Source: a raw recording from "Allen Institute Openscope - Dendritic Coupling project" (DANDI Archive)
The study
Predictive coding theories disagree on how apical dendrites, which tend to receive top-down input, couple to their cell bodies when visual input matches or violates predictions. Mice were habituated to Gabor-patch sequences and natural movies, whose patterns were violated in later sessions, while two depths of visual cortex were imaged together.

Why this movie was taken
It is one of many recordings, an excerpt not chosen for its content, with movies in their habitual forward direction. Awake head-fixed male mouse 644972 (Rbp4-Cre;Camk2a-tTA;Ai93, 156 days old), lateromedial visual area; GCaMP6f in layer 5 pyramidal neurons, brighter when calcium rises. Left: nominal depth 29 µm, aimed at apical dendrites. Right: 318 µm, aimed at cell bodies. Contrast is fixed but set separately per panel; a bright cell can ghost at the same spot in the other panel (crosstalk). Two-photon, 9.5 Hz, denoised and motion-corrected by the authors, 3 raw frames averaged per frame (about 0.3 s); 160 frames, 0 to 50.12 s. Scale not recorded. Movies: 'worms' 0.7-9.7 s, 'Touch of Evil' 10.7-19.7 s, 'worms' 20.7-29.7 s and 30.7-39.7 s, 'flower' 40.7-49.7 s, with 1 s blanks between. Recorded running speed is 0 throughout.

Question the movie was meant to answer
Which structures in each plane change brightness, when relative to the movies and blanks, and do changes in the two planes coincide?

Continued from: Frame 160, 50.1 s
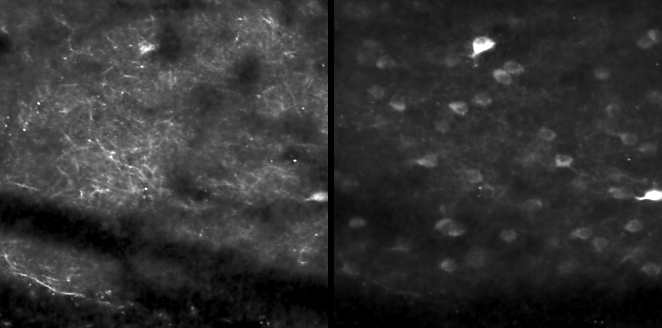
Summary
Layer 5 pyramidal neurons integrate input at their deep somata and in apical tufts near the surface. GCaMP6f reports calcium from spikes or dendritic events in either compartment. In this stationary mouse, somata mostly fired sparsely and in turn, with transients lasting from under a second to the roughly 2 s plateau of one neuron (11.7-13.6 s). Tuft branches mostly flared for under a second, as in the three segments of 5.4-5.7 s.

Joint rises punctuated this pattern: during movies at 3.5, 5.4, 9.1, 15.4, 17.0, 24.9, 35.6-35.9, 37.8, 41.0, 43.8-44.4 and 48.9 s, in a blank at 10.1 s, and across an offset at 39.7-40.0 s. The edge neuron loaded its deep dendrites at 39.7-40.0 s and again at 44.1-44.4 s; its soma then stayed raised, slowly declining, to the end. At 49.8-50.1 s, in the closing blank, an upper soma fired strongly.

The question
The movie answers partly. Individual somata and deep dendrites changed brightness below, and short tuft branches, beads and spots above, during movies and blanks alike. Onsets and offsets gave no consistent response: both planes rose after the first offset (10.1 s) and the last onset (40.7-41.0 s), but not after the second offset, and after the third only two somata rose. The planes coincided at the times above. They diverged at 11.7-13.6 s (soma without a comparable tuft rise), 36.6-36.9 s (beads without a new somatic burst), 38.1-38.8 s (tuft as a soma fell) and 49.8-50.1 s (strong soma without tuft). Superficial patches at active somata's own positions are probably crosstalk. Two pairings recurred, but no tuft was traced to its soma, so coincidence does not measure coupling within a neuron.

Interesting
1. One soma near the vessel's shadow burst twice (3.5 and 35.6-35.9 s), and the same short branches beyond the vessel flared in the same frames both times. They may be its tuft. The events fell 2.8 and 4.9-5.2 s into 'worms', so they were not tightly locked to the scene. Confidence is moderate at most: there are two events, and one burst of what appears to be this soma in a later recording of this mouse brought no clear flare there. Tracing the dendrite would test it.

2. A long tuft branch and a short piece near the vessel brightened with the edge neuron at 39.7-40.0 and 43.8-45.4 s, and apparently the same branch did so in the later recording. The edge soma's weaker rise at 31.5 s brought no such flare. This fits V1 work in which almost all layer 5 tuft events also appeared in the soma, while around 40% of somatic events weakened on the way to the tuft [PMC6974354]. Confidence is moderate, because an upper soma also burst at 43.8 s and the short piece flared with it at 37.8 s. Sparse labelling with fast volumetric imaging and somatic recording would test it.

3. A set of three upper tuft segments flared together at 24.9 and 38.1-38.5 s, and more weakly and unequally at 15.4-15.8 s, in two different movies and with no consistent soma. They may be one neuron's tuft, its soma outside the deep plane: sibling tuft branches in V1 correlate at about 0.92 [PMC6974354]. Confidence is moderate in shared parentage and low in any visual cause. Tracing, many repeats and time-shuffled comparison would test it.

